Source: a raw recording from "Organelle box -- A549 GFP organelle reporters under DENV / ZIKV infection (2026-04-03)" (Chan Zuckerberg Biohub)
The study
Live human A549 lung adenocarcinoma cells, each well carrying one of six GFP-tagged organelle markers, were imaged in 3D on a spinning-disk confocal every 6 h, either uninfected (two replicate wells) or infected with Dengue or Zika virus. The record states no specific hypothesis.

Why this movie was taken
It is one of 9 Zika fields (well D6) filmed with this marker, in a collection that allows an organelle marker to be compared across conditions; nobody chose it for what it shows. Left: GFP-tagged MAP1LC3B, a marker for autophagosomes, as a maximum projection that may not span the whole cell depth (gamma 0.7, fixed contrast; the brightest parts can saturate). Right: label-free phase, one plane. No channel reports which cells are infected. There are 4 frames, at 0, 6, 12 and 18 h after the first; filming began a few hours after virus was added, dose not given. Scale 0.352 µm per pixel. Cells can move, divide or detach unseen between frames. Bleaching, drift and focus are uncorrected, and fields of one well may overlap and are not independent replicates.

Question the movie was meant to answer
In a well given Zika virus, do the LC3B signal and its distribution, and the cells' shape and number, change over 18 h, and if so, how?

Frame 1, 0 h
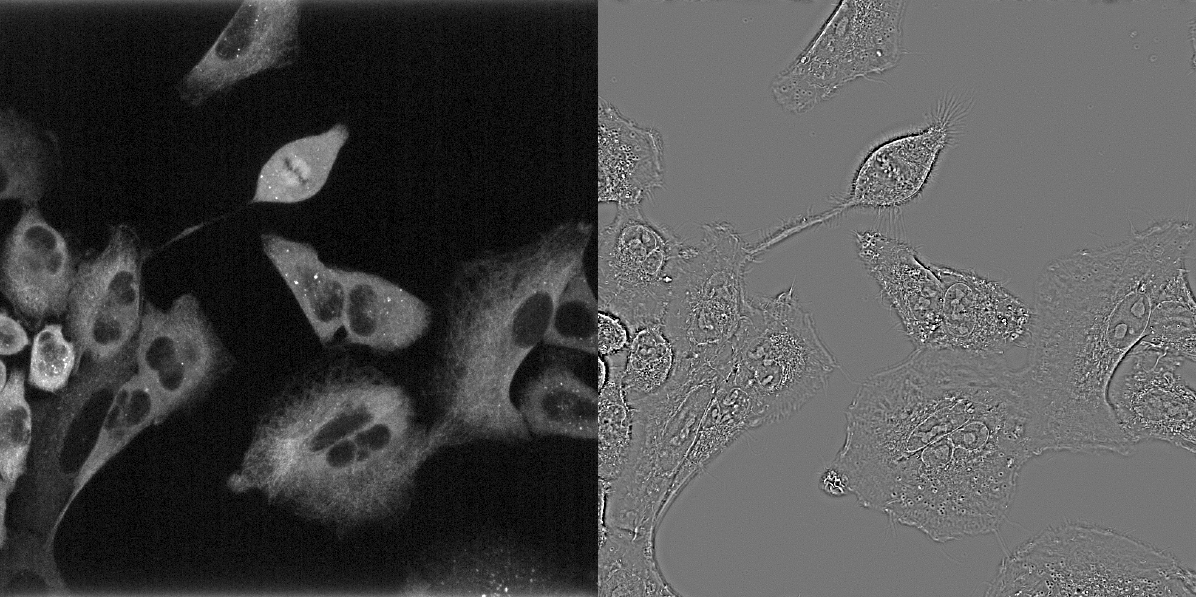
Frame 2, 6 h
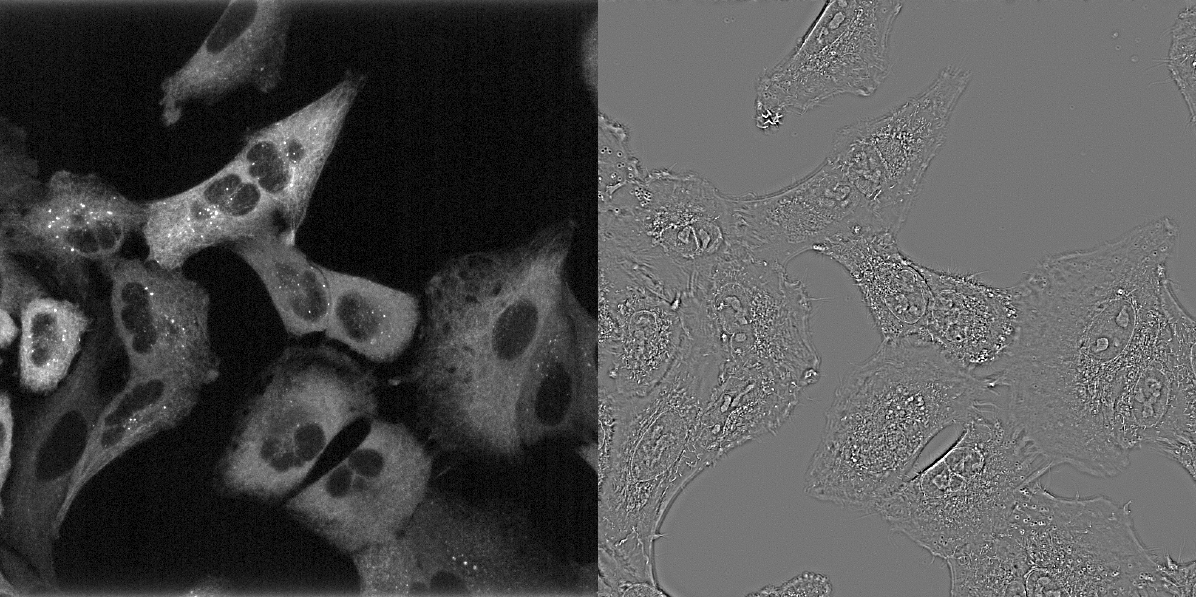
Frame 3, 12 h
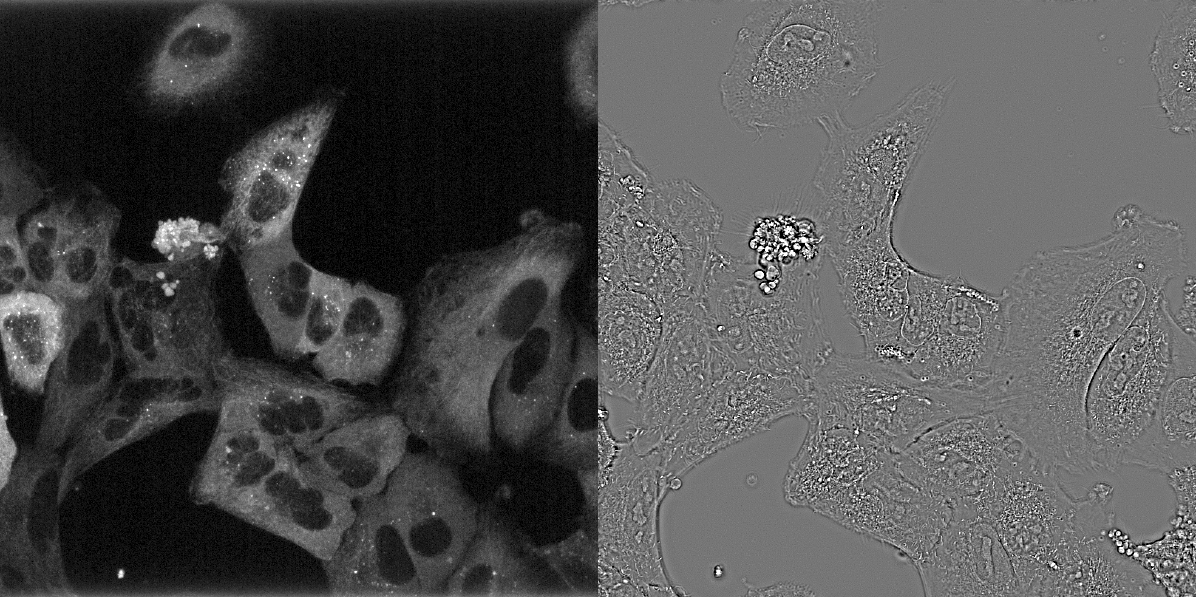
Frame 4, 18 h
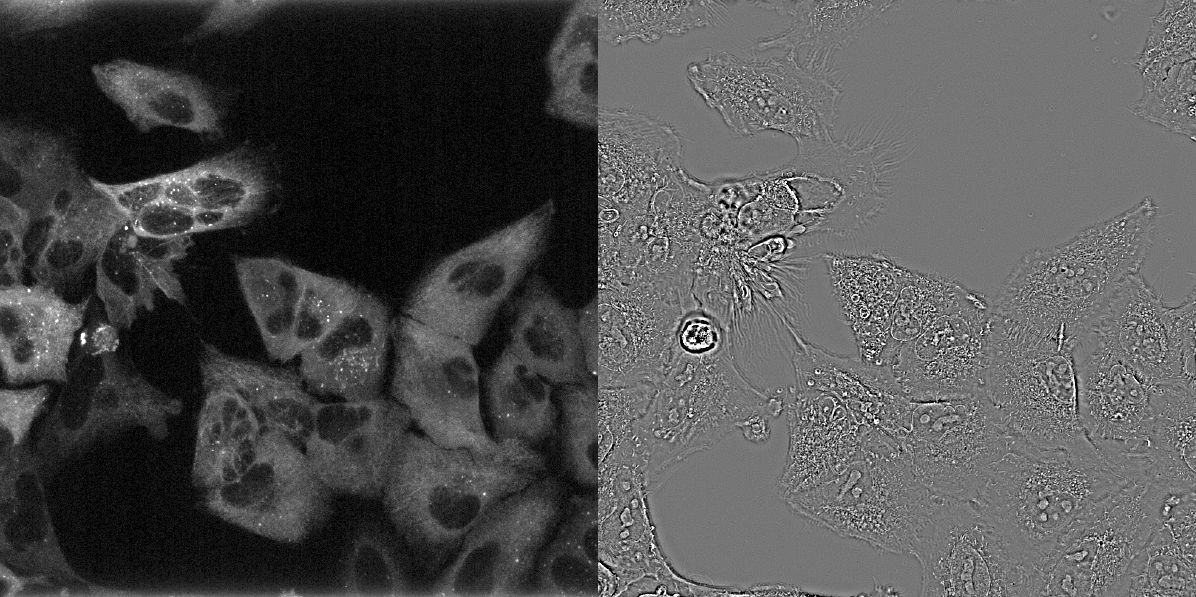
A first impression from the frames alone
A cell becomes split into several LC3B-excluding compartments within 6 h. The likely precursor at 12 h has one nucleus and one small body. At 18 h, LC3B-rich strands with puncta separate roughly five dark compartments, one with a smooth interior and a sharp phase outline. The cell still holds its bright cytosolic LC3B, so its membrane has probably not ruptured. Zika is known to drive ER-derived vacuolation and a paraptosis-like death. Swollen endolysosomes, a cell-in-cell structure or a fragmented nucleus could look similar. LC3B on the compartment edges may be squeezed cytosol or may be lipidated onto the vacuole membrane.

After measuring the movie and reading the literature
Giant smooth vacuoles in a few virus-exposed cells
In a well given Zika virus, one human lung cell that looked ordinary at 12 h contained at 18 h one or two large smooth bubbles beside its nucleus; about five such cells were found in four of five virus-exposed fields and none in three uninfected fields, too few to prove that virus caused them.

At 12 h the bright cell near the upper centre of this Zika field is spread and ordinary: one nucleus and, beside it, a small round LC3B-poor body ringed by phase-bright granules. At 18 h the cell most likely to be the same one is crowded with about five LC3B-dark compartments, separated by bright strands carrying puncta. Its identity across the 6 h gap is inferred.

The compartments are not alike. The upper-right one is smooth in phase (SD 12), about 93 µm², closed by a sharp outline, with GFP 28.5 against 61-172 in cytosol and 3.6 outside the cell. The small lower-right one is probably similar. The lower large one is textured and most likely the nucleus. The granular middle one resembles the juxtanuclear body seen at 12 h. The left one is undecided. So the cell did change, but "split into five" overstates it: one or two, perhaps three, new spaces lie between older structures. LC3B rises outward to a broad plateau with no narrow peak, which favours displaced cytosol over an LC3B coat. The maximum projection could hide a thin rim and makes compartment counts approximate; the closed outline comes from the single phase plane.

Similar spaces occur in about five cells in four of five infected movies at 18 h (main, ZIKV_1, ZIKV_4, DENV_4) and in none of three uninfected movies. In a shuffled sheet of the 64 sharpest smooth regions, all nine that I called vacuoles were infected, at 18 h, and none of 24 uninfected regions qualified. Against this, the automatic counts do not separate conditions, I had seen several examples beforehand, ZIKV_2 had no clear case, and four of five against none of three fields gives p of about 0.07 with one well per virus. The link to virus is therefore suggestive only.

The best reading is flavivirus-associated cytoplasmic vacuolation, plausibly of dilated ER. Macropinocytic or endolysosomal swelling, and rare vacuolation unrelated to virus, remain open; cell-in-cell, lobed nuclei and overlap fit less well. Infection of these cells, origin of the membrane and mode of death were not tested.

The record reports no result. Extensive ER-derived vacuolation and paraptosis-like death in Zika infection are established, per the review PMC6971992 and PMC9555206; the original, Monel et al. 2017, could not be opened. Juxtanuclear replication compartments are also known and may explain the granular body. What remains is a live LC3B/phase view in A549 of a known kind of change, with a crescent geometry clear in two cells.

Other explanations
1. Macropinocytic or endolysosomal vacuoles (methuosis-like, or swollen LAMP1 compartments): same appearance, no marker to decide. ~30%.
2. Rare vacuolation unrelated to virus (stress, death of neighbours, imaging), missed in uninfected fields by small numbers: fits p of about 0.07-0.09 and one well per virus. As a cause it competes with virus; ~30%.
3. Cell-in-cell (entosis) or engulfed corpse: the round body inside crescents in DENV_4 and ZIKV_4 resembles an inner cell, and a dead blebbed neighbour touches the main cell at 12 h. Against: in DENV_4 the nucleus inside resembles the single nucleus at 12 h and no separate host nucleus is obvious in the shell; the main cell's smooth compartment has no cell-like content. ~12%; the left blurred compartment could still be debris.
4. Lobed or fragmented nucleus: true of some cells with many dark bodies (main at 6 h; uninfected2_3) and likely for the lower big compartment, but the smooth one lacks nucleoli and is much more sharply outlined. ~8%.
5. Gap or overlap of two cells in projection: interior GFP well above outside, outline closed. ~5%.
6. LC3 lipidated on the vacuole membrane: no narrow rim; unsupported, not excluded by a projection.
(Items 1-5 answer different questions, origin and cause, so they do not sum to 100%.)

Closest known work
Nearest opened: PMC6971992 (passages read), a review stating that time-lapse and electron microscopry showed extensive ER-derived vacuoles in Zika-infected cells ending in paraptosis-like death, not affected by ZVAD. Same: large cytoplasmic vacuoles with Zika. Differs: no A549/LC3B record in the passages read. Left as new here: only a live LC3B-plus-phase view in A549, and a suggestive crescent geometry in about 3 cells.
The primary study, Monel et al. 2017 EMBO J (PMC5470047): attempted, not in the open collection; known only through citing papers.
PMC9555206 (passages read): vacuoles in 217 of 247 (88%) Zika-infected neural progenitors; cites Monel for HeLa, fibroblasts and astrocytes. Far more frequent than the about five cells here.
PMC13517270 and PMC10754076 (passages read): large juxtanuclear ER replication compartments (50-300 µm² in the latter). They fit the granular dim body, not the smooth vacuoles.
PMC9431523 (passages read): Zika cytopathic effect in A549 by impedance and light microscopy; no vacuolation in the passages returned.
PMC7697661 (abstract only): numerous vacuoles in Zika-infected neural progenitors.
PMC9267113 (abstract only): methuosis in A549, basis for rival 1.

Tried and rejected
Measurements against the reading: (a) all LC3B-dark holes and their phase-edge strength: dominated by nuclei, no clean separation. (b) First smooth-region detector: found the main compartment, but per-frame counts are similar in all conditions (18 h: main 3, ZIKV_2 4, ZIKV_1 4, ZIKV_4 6, DENV_4 6; uninfected 1, 6, 7); it also picks up gaps and nuclei. (c) Sharp-outline detector, outline score >55 at 18 h: infected 4, 5, 10, 4, 11; uninfected 3, 12, 6, again mostly nuclei; the difference rests on my eye sorting of the top 64. (d) No LC3B rim. (e) ZIKV_2 had no clear case.
Also rejected: that all compartments are nuclear lobes, or all vacuoles (textures differ). One suspected uninfected case (uninfected2_3) proved to be a lobed nucleus with nucleoli. Compartment intensities from a check were mis-scaled and redone in a check.

